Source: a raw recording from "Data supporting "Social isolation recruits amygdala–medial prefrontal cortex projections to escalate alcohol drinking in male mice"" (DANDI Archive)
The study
The authors image neurons of the basolateral amygdala (BLA) or medial prefrontal cortex in male mice before or during social isolation, in a cued drinking task or a resident-intruder task, to ask how isolation and the BLA-prefrontal pathway affect alcohol drinking and neural responses to alcohol and social contact.

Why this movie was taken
It is one of many recordings, not chosen for what it shows. Freely moving male C57BL/6J mouse M1-1, before isolation, is in its home cage with an unfamiliar juvenile, added roughly 30 s before the clip and present throughout. The clip lies within the 5-min period of 20 Hz red-light (590-650 nm) stimulation of Chrimson-expressing BLA axon terminals. One-photon miniscope imaging of prelimbic cortex through a GRIN lens; GCaMP7f brightens when a neuron is active. Left: background-filtered fluorescence. Right: rise above each pixel's 25th percentile in this clip (a difference, not dF/F). 200 frames, 0-59.7 s, about 0.3 s apart, each averaging 3 raw frames; fixed contrast. Motion and bleaching are uncorrected; scale, behaviour and contact times are not given; there is no pre-stimulation period in the clip.

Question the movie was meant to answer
What activity do prelimbic neurons show while a juvenile is present and BLA terminals are stimulated, before isolation?

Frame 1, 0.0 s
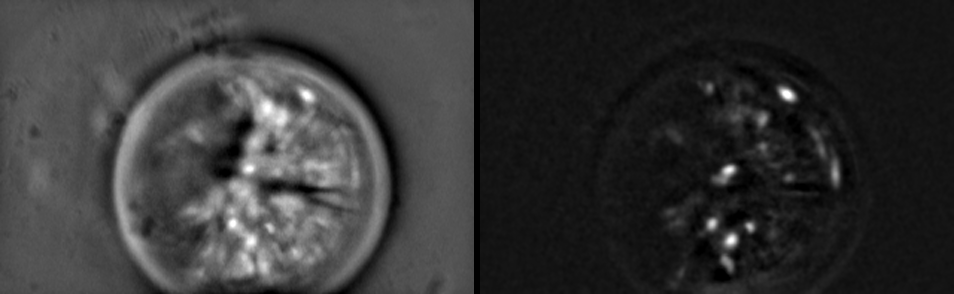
Prelimbic neurons integrate social, emotional and motivational inputs, and here they are filmed through a GRIN lens in a mouse that has shared its cage with a juvenile for about 30 s. Spikes open voltage-gated calcium channels, and GCaMP7f brightens as it binds the incoming calcium. After brief responses in mouse cortex it falls to half in about 0.3 s (PMC10060165), but it lingers longer when a cell has taken up much calcium, so each soma reports firing over its recent past. BLA axons, known from other work to excite prelimbic neurons directly and to evoke feedforward inhibition (PMC9803354), are being driven through Chrimson at 20 Hz; their net effect could therefore be excitation of some cells and inhibition of others.

At this moment activity is sparse and distributed: about ten compact, soma-sized spots stand above their own low level, including a cluster of four or five below the branching dark vessels, a neighbouring bright-dim pair near the centre, and one strong cell toward the lens rim. Most of the labelled tissue stays near its low level, while the dim side of the lens probably holds fewer expressing or in-focus cells. Thin streaks along a vessel and the rim are more likely tissue movement than firing. Because stimulation and juvenile are both already present, this frame cannot say which, if either, recruited these neurons.

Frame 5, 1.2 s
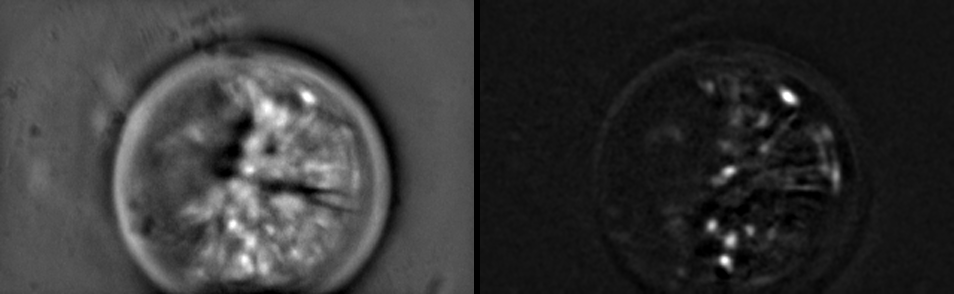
The same small set of prelimbic neurons stays active, but most of it is already fading rather than firing harder. In the cluster below the vessels three cells dim within 1.2 s, one of them to about half, while the lowest cell doubles its signal. These neighbours therefore do not rise and fall together, as would be expected if each integrates its own mix of inputs.

The strong rim cell and the brighter cell of the central pair change little. Some continued firing could be topping up their calcium, but slow clearance after an earlier burst would look much the same over so short a time. A weak new spot also appears above the central pair.

From 0.9 s, a thin line extends from a small spot toward the rim cell. It could be a calcium-filled dendrite, but streaks strengthen along the nearby vessels at the same time, so tissue movement is at least as likely.

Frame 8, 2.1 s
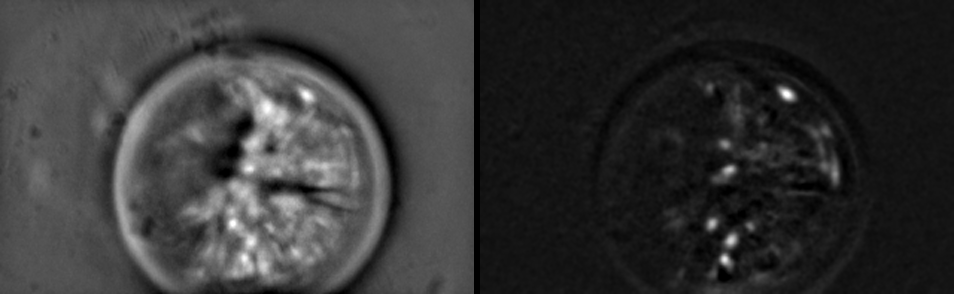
One more prelimbic neuron joins the active set. The weak spot just above the central pair nearly doubles from 1.2 to 1.8 s and then holds, while the brighter cell of the pair loses about a quarter of its signal. GCaMP7f responds to a brief burst within a few hundred milliseconds, so this slower climb suggests a run of spikes building up calcium. A lone recruit beside a fading neighbour fits input selective to that cell; 20 Hz BLA drive, social input or ongoing local activity could each supply it.

The strong rim cell stays bright, so renewed firing probably offsets clearance there. The lowest cell of the lower cluster starts to lose its earlier gain by 2.1 s, as expected if its firing has slackened, though movement could contribute.

The thin line toward the rim cell fades, returns and vanishes at 0.3 s steps in time with the vessel streaks, while the somata change more smoothly, so tissue movement now explains it better than a dendrite.

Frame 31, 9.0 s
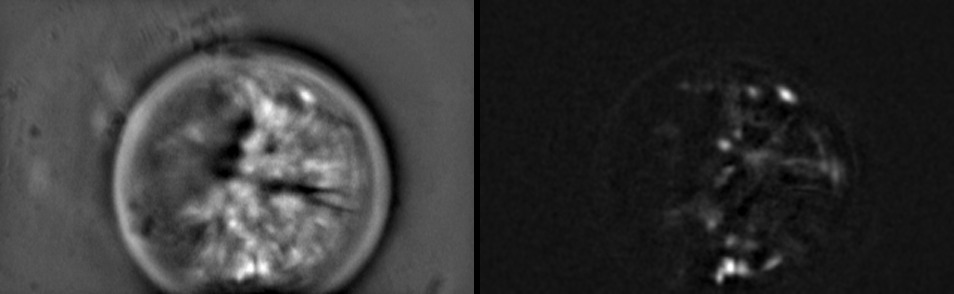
The active prelimbic ensemble turns over while the stimulation and the juvenile's presence continue. All four cells in the cluster below the vessels dim over several seconds, and the brighter cell of the central pair fades steadily, to about half by 5 s. Its dimmer partner fades as well but then fires again between 5 and 6 s and briefly becomes the brighter of the two. At the lower lens edge, a tight group climbs in steps from about 5.4 s and is strongest at 9.0 s. The rim cell and the recruit above the pair stay bright throughout, so the decline is cell-specific rather than bleaching.

One cell beside the vessels fires abruptly at about 5 s and then falls to half in roughly 2 s without a second rise. That shape fits a single burst, and it shows that calcium signals clear slowly here, so a lingering glow need not mean continued spiking.

Broader, softer patches also come and go: one below the pair around 3.3 s, others beside the recruit and above the cluster from about 4.5 s. These are probably out-of-focus somata or dendrites, whose light one-photon imaging does not reject.

Steady 20 Hz BLA drive alone would not readily predict such staggered handovers; changing social or behavioural input, local inhibition or adaptation could shape them.

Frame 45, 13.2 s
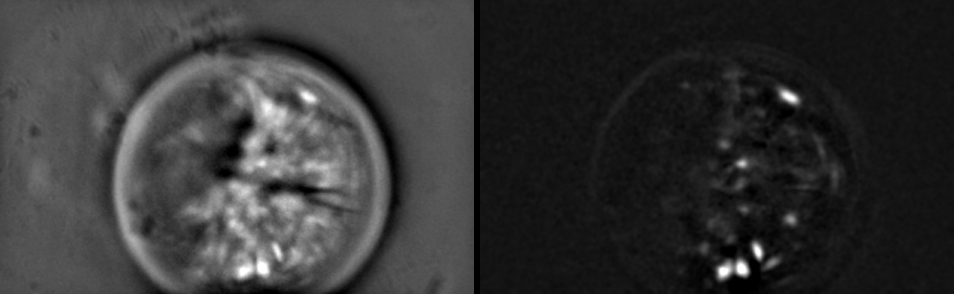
A fresh set of prelimbic neurons switches on within about 1.5 s while the older ensemble persists only in part. An elongated cell just above the lower-edge group rises from 12.0 s, a round cell farther up toward the rim side from 12.6 s, and a compact central cell just after, with weaker spots below it. Streaks along the vessels weaken over this time, so calcium influx explains these compact signals better than movement does.

These staggered onsets in separated cells could share an input, such as a social or behavioural event. With so many independently active neurons, however, a few onsets this close together can also arise by chance. Ongoing BLA drive could bias which cells respond, but steady 20 Hz pulses do not by themselves explain this timing.

The lower-edge group has settled into two strongly bright cells. The rim cell brightens again from about 11.7 s, suggesting renewed firing that movement may exaggerate. The earlier recruit above the pair dims gradually, as expected when firing slackens and calcium is slowly cleared.

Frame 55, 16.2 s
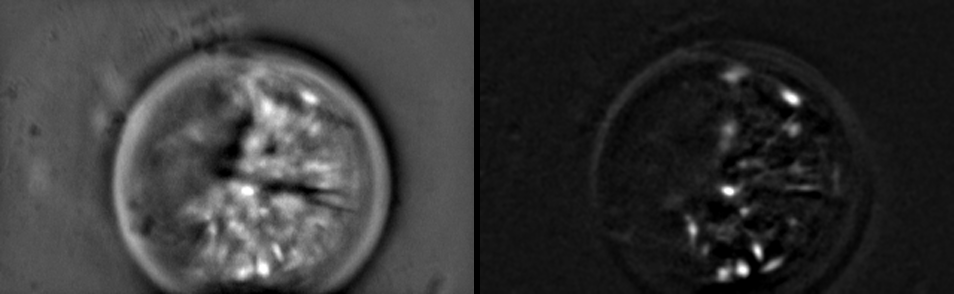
Prelimbic activity passes to new neurons within seconds. A cell beside the branching vessels climbs from about 13.5 s and becomes one of the brightest by 15.3-16.2 s, probably because repeated spiking adds calcium faster than it is cleared. Its gain persists at 15.3 s, when the vessel streaks nearly vanish, so movement is an unlikely cause. A cell below the strong rim cell rises over about 1.5 s, peaks near 14.7 s and then dims, while an elongated cell on the dimmer side of the lower field joins only from 15.3 s.

Of the earlier set, the round cell and the compact central cell fade over about 2-3 s, fitting short bursts followed by calcium clearance. The elongated cell above the lower edge peaks near 14 s and dims more slowly; larger calcium loads or some continued firing could explain that.

Within the lower-edge pair one cell weakens, whereas the rim cell strengthens and holds, so firing is probably being renewed there. BLA drive may bias this sequence, but these frames cannot separate it from social input.

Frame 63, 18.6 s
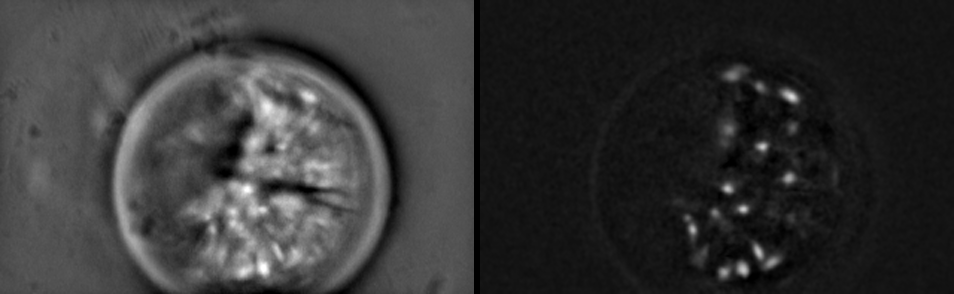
Prelimbic neurons continue to hand over activity, with several new cells switching on as one of the strongest winds down. A compact cell inward of the rim cell lights up from 16.5 s and climbs for 1.5 s to a peak at 18.0 s, suggesting a run of spikes, then dims slightly. It lies at the end of the thin line noted earlier, but keeps its signal when the line and vessel streaks vanish at 18.6 s, supporting a real soma and a movement-made line.

The bright cell beside the branching vessels stays near its maximum until about 17.4 s and then loses nearly half its signal by 18.6 s, as expected when spiking slackens and calcium is cleared; it is still one of the brighter cells. The cell below the rim cell also keeps dimming.

By 18.3 s, a small neighbour of the rim cell and a cell near the outer vessels emerge, both clearer at 18.6 s; a small cell below the fading one brightens too. The tissue settles at the same moment, so movement may contribute to these late gains, and onsets this close can coincide by chance. Constant BLA drive alone would not readily explain this staggered recruitment.

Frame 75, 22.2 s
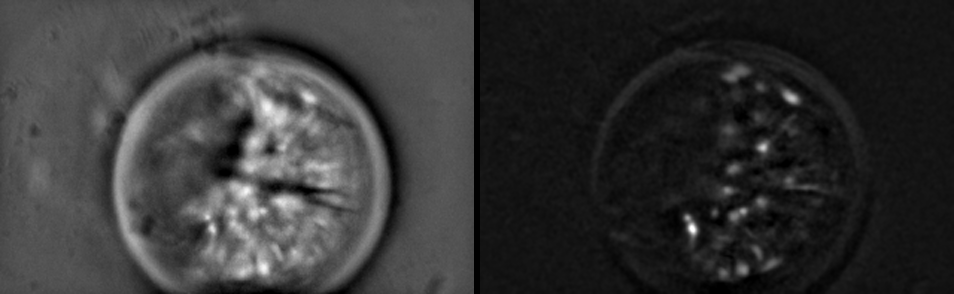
Prelimbic activity now passes through a run of staggered onsets, mostly around and below the branching vessels, as earlier participants wind down. One cell below the vessels appears at 19.8 s, another near the vessel branch point at 20.4 s, and a third beside an already active neighbour by 21.0 s. All three keep their signal at 21.6 s, when the vessel streaks nearly vanish, supporting calcium influx over movement.

The elongated cell on the dimmer side of the lower field, moderately active since about 15 s, then jumps by 21.6 s and stays bright, probably because a new burst adds calcium to an already raised level.

The cell near the outer vessels peaks around 19.2-19.8 s and fades over about 2 s, fitting slackened firing and calcium clearance. The compact cell inward of the rim cell also fades, then rebounds at 22.2 s; this may be renewed firing, though movement returns too.

Onsets roughly 0.6 s apart suggest cell-specific or locally relayed input more than uniform following of the 20 Hz BLA drive.

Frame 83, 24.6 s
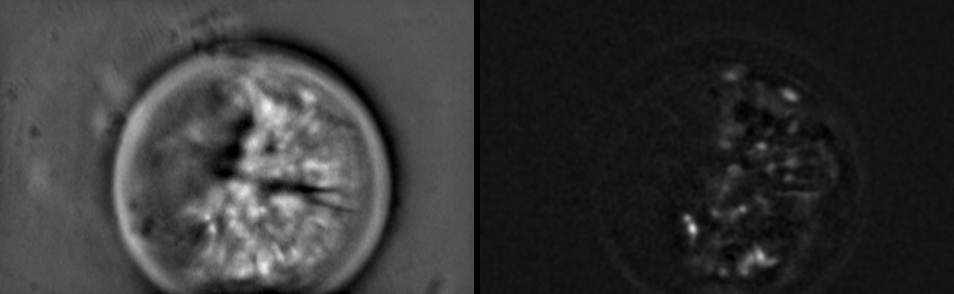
Most prelimbic cells active a few seconds ago now wind down, while a few neurons fire briefly and weakly. A cell between the compact cell inward of the rim cell and the vessel below is faint at 22.5 s, bright at 23.1 s and down to about half by 24.6 s. This fast rise and slower fall fits a short burst followed by calcium clearance, and the vessel streaks nearly vanish just after its peak. The recruit that joined above the central pair in the first seconds also brightens again at about 22.8 s, and the cell beside the vessels that flashed near 5 s gives a smaller flash at 24.3-24.6 s, so the same neurons can be drawn back in.

The compact cell stays bright at 23.1 s in that still tissue, supporting the earlier idea of renewed firing, then dims. Cells around and below the vessels also fade. The elongated cell on the dimmer side remains the brightest but loses about a quarter of its signal, as slow clearance after its burst would predict.

From 24.3 s, tissue between the elongated cells at the lower edge brightens. Local recruitment is possible, but streaks return too, so movement may contribute. Steady BLA drive evidently does not hold most of these cells at a sustained level.

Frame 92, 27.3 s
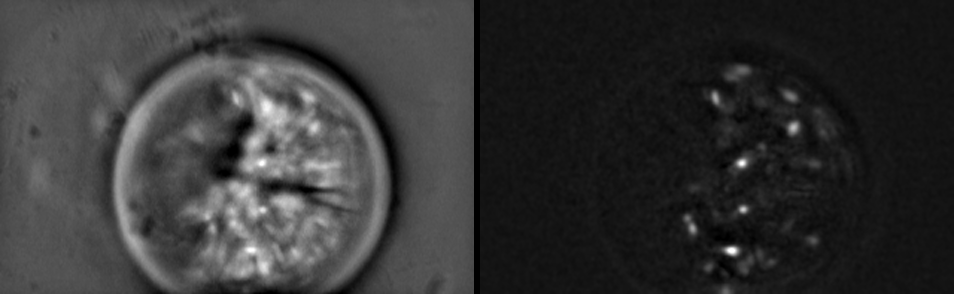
After a mild lull, prelimbic activity moves on as several widely separated neurons switch on in sequence. The cell below the strong rim cell and a small cell below the vessels brighten by 25.2 s. A lower-edge cell follows at 25.8 s, a central cell beside the vessels at 26.4 s, and one along the upper vessel margin is clear by 27.0 s. The lower-edge and central cells climb over about 0.6-1.2 s and stay bright, suggesting spike trains that add calcium faster than it is cleared. The first two dim slightly by 27.3 s, so their firing has probably slackened.

Vessel streaks peak near 25.5 s and then fade while these compact signals persist, supporting calcium influx over movement. The broad lower-edge brightening from 24.3 s fades too, so it was probably partly movement; the new cell beside it is a separate event.

The elongated cell on the dimmer side continues the smooth decline that followed its burst near 22 s, and the rim cell, falling since about 18 s, is now at under half its peak. These spread-out onsets suggest cell-specific drive or local relay on top of any constant BLA influence.

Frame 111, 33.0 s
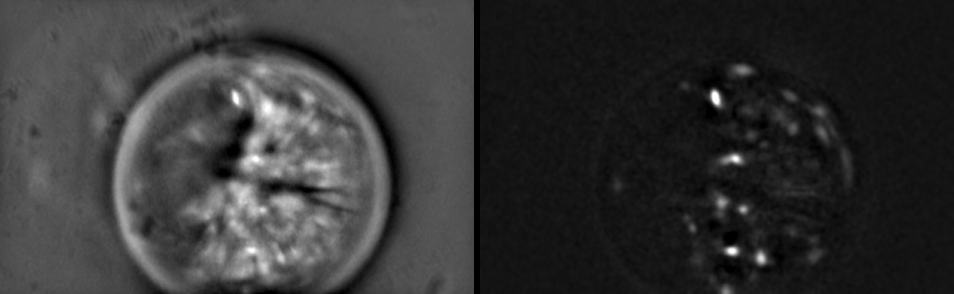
One prelimbic neuron now dominates while the active set around it keeps changing. The cell along the upper vessel margin climbs steeply from 27.3 to about 29 s and then stays intensely bright, gaining slightly until about 32 s. A burst that stopped at 29 s should have lost roughly half its signal by 33.0 s, judging from the decay of other cells, so firing was probably sustained. The lower-edge cell dips near 30 s and then recovers, suggesting two bouts of firing, and a neighbour brightens in steps at 28.8 and 30.6 s.

Beside the vessels, the central signal passes from the first cell to one touching it: the peak elongates at 28.8 s and sits over the newcomer by 30-32 s as the first cell fades. By 33.0 s a third neighbour begins to show on the far side. Adjacent neurons are thus taking turns, probably because each has its own input.

The strong rim cell, the cell below it and the elongated cell on the dimmer side keep fading smoothly, as clearance without new firing would predict; no active inhibition is needed. Two stretched signals near the rim brighten and persist with little relation to tissue movement, so they are probably neurons elongated by poor focus at the lens edge.

Soft patches appear beside and below the central cell at 30.0 s, and the lower one sharpens by 33.0 s, favouring real recruitment. BLA drive might support the persistent cells, but cannot be separated from social input.

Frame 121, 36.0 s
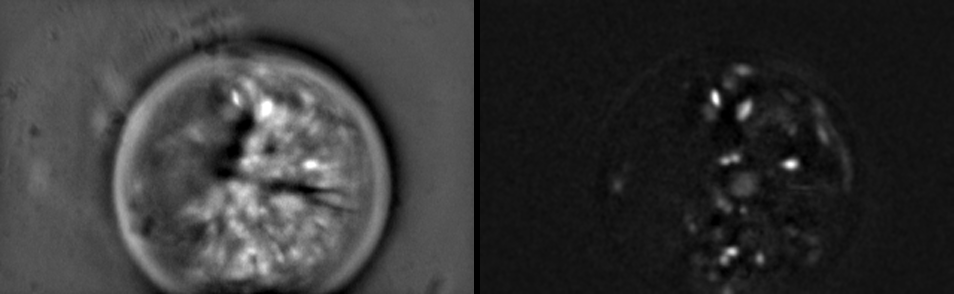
A prelimbic neuron beside the branching vessels fires strongly while several long-active cells wind down. It is faint at 33.6 s, near its brightest by 34.5 s, when vessel streaks are weak, and only slightly dimmer at 36.0 s. That fast rise and slow decline suggest a burst followed by reduced firing as calcium clears. It sits where a cell flashed near 5 s and more weakly near 24.5 s, so the same neuron has probably been recruited again, now far more strongly.

The central cell's sideways extension resolves into a second compact peak, supporting the idea of another adjacent neuron. Its older neighbour then dims, as do the lower-edge cell, its neighbour and the soft group below the centre, which had briefly strengthened around 33.9 s.

Across the upper vessel from the long-bright cell, another neuron builds faintly from 33.9 s and jumps by 36.0 s. A second peak appears beside the lower-edge cell between 35.1 and 36.0 s, in the place of the lowest cell of the initial cluster, and a broad, round glow, probably a deeper, out-of-focus cell, rises below the central pair. The three onsets fall within about a second, but a coincidence of this size could be chance, and constant BLA drive alone would not set the timing.

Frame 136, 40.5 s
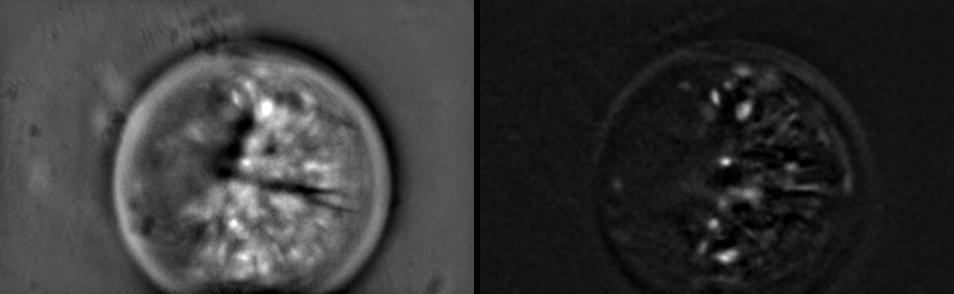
Prelimbic activity thins out modestly as the dominant neurons wind down, while one central cell fires anew. The neuron beside the branching vessels dims steadily, halving in about 3 s and leaving a faint remnant by 40.5 s. That is the usual pace of decay in this recording, so its firing may simply have stopped while accumulated calcium cleared. The newcomer across the upper vessel peaks around 36.6-37.5 s, then declines, as does its long-bright neighbour, so even the most sustained cell is slackening.

The two adjacent central cells fade together until about 38 s, but only one rebounds, jumping by 39.0 s, when vessel streaks are weak, and holding that level. This split supports two separate neurons and renewed, cell-specific drive.

The broad glow below them stretches as streaks return at 36.6 s, then weakens; out-of-focus neurites are possible, but movement probably contributes. Its side nearest the vessels brightens again from 39.9 s, possibly a separate cell. Farther down, a compact cell emerges at 39.3-39.6 s in the same place as one of the cluster cells active at the start, suggesting that this neuron has been recruited again. Strong movement at 40.5 s makes the latest lower-edge gains uncertain. Continuous BLA drive has not prevented the decline elsewhere.

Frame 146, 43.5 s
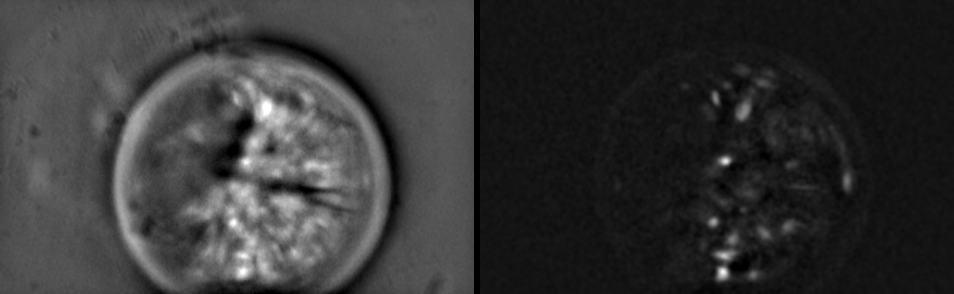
Prelimbic activity shifts toward the lower field, where neurons switch on in sequence as the central glow fades. The lower-edge cell, left uncertain amid movement at 40.5 s, stays bright when the tissue is nearly still at 41.1-41.4 s, so its gain was probably real firing. A cell just below it, at the field edge, builds to become one of the brightest by 43.5 s, while the lower-edge cell dims.

Three softer, separate spots also emerge between the lower-edge cell and the vessels: two are clear by 42.6 s and the one nearest that cell by 42.9 s. All persist as streaks weaken at 43.5 s, favouring calcium influx. The last lies where another member of the initial cluster was bright at 0 s. With the cell that returned at 39.6 s and the lower-edge cell, much of that cluster is now active again, one cell after another rather than together. Recurrent local connections or a repeated input could bring it back; neither BLA drive nor social contact can be singled out.

The compact part of the central glow peaks at 40.8 s, survives the still moment and halves over about 2 s, so it was more likely neuronal activity than movement. The persistent central cell dips and brightens again, suggesting renewed firing, though movement may exaggerate the dip.

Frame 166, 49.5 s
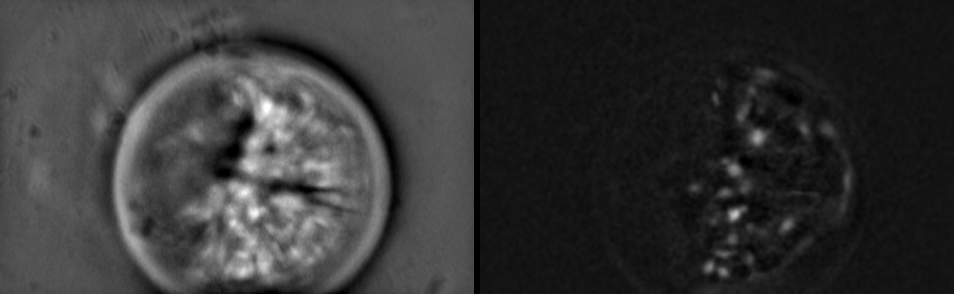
Prelimbic activity spreads back out from the lower field, passing through brief bursts below the vessels to new neurons on both sides of them. The persistent central cell and the bright field-edge cell fade over several seconds, as expected when firing slackens. Below the vessels, one neuron rises steeply to a peak at 45.0 s and declines; it occupies the place of a further member of the initial cluster, so that group has now largely been active twice. A neighbour peaks by 46.2 s, falls to about 40% by 48.6 s, then jumps back at 49.2-49.5 s. That cycle fits two separate bursts, with only partial calcium clearance between them.

Above the vessels, a soft patch sharpens after 46.5 s into a compact neuron that is strongest at 49.5 s, suggesting accumulating spikes. Two cells near the upper rim side rise by 46.5-47.4 s and then dim, although rim movement may contribute. A further cell beside the field-edge cell brightens from about 48 s.

By 49.5 s another cell has risen just below the fading central one, where a cell also fired near 21 s. It starts slightly before the re-firing neuron, which two cells cannot distinguish from chance. Since steady BLA drive continues throughout, local inhibition, refractoriness or changing social input probably shape these bursts.

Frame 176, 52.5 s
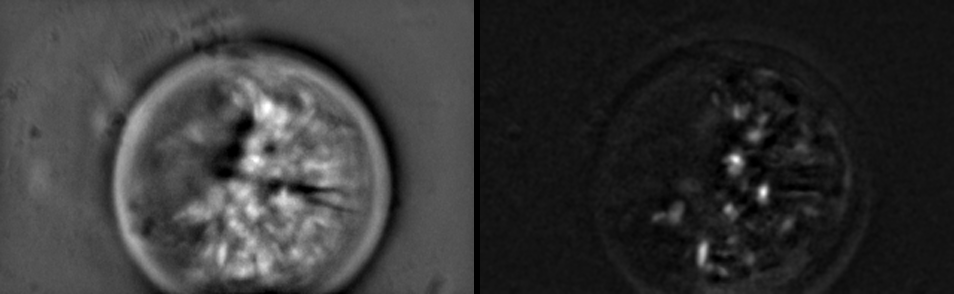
Prelimbic activity moves to a new set of neurons around the vessels and toward the dimmer side of the lens. A cell beside the lower vessel starts to rise at 51.0 s, is bright by 51.6 s and still climbs slightly at 52.5 s. An elongated cell in the lower field follows from about 51.6 s and strengthens too. Both begin while vessel streaks are weak, favouring calcium influx over movement; onsets about half a second apart in two cells do not establish a shared input.

The central cell that rose at 49.5 s is joined by its neighbours. The signal widens upward at 50.7-51.3 s and then, by 52.5 s, sharpens over a second neuron just above as the first dims. This neuron lies where one of the adjacent central cells was bright near 31 s, so the site is again passing activity between touching cells rather than holding one cell on.

Two soft spots on the dimmer side, barely visible at 51.9 s, emerge by 52.5 s, probably as out-of-focus neurons, although movement may exaggerate them.

The neuron above the vessels and the lower-edge group dim. The re-firing cell below the vessels dims too, while a cell touching it brightens at about 51 s. Constant BLA drive thus again accompanies selective turnover.

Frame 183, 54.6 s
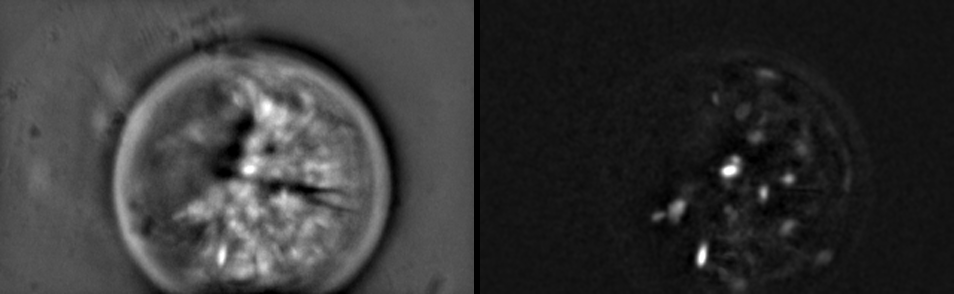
Prelimbic activity concentrates in a few strongly firing neurons, and dominance passes between two adjacent central cells. The upper one dims steadily while the one touching it climbs from 52.8 s to become one of the brightest by 54.0 s and stays there. Tissue shift cannot easily explain this, because both peaks stay in place as the vessel streaks fade. The opposite trends suggest cell-specific drive. Local inhibition between them is possible, but the upper cell may simply have stopped firing.

The elongated lower-field cell also keeps building to a bright plateau by about 54.0 s, implying repeated spiking. Across the vessel, a small neuron emerges at 52.8 s, peaks near 54.0 s and then eases, fitting a shorter burst. The cell beside the lower vessel dims after 53.4 s, as does the small pair below it.

The dimmer-side spots persist and strengthen in stiller tissue, so they are probably real, slightly out-of-focus neurons. The same BLA drive again accompanies divergent responses, even between neighbours.

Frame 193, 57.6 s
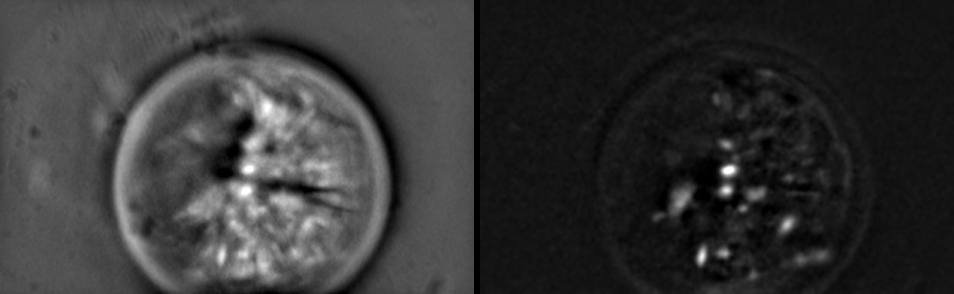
Several prelimbic neurons switch on within about a second around the central neuron that has stayed strong since about 54 s. One above it brightens first, from about 56.7 s, one just below it from 57.0 s, and a small cell beside the elongated lower-field neuron by 57.3 s. Vessel streaks and dark surrounds grow at the same time, so movement may exaggerate the gains. Still, the central cell stays in place and the new peaks are compact and separate, favouring calcium influx. The cells above and below lie where the first recruit and the vessel-side cell of about 16 s were bright, so familiar sites are being drawn in again. A shared input could link them, but three onsets this close can also be chance.

Other changes are slower. Beside a small active cell near the vessels, a softer neighbour builds from 55.2 to 56.1 s, then both dim by 57.6 s. A cell farther down toward the rim side climbs until about 57 s, suggesting continued firing, and another near the lower rim peaks around 56 s. The elongated lower-field cell keeps dimming from its peak at 54 s, and the central cell's upper partner nearly disappears, consistent with slackened spiking and calcium clearance.

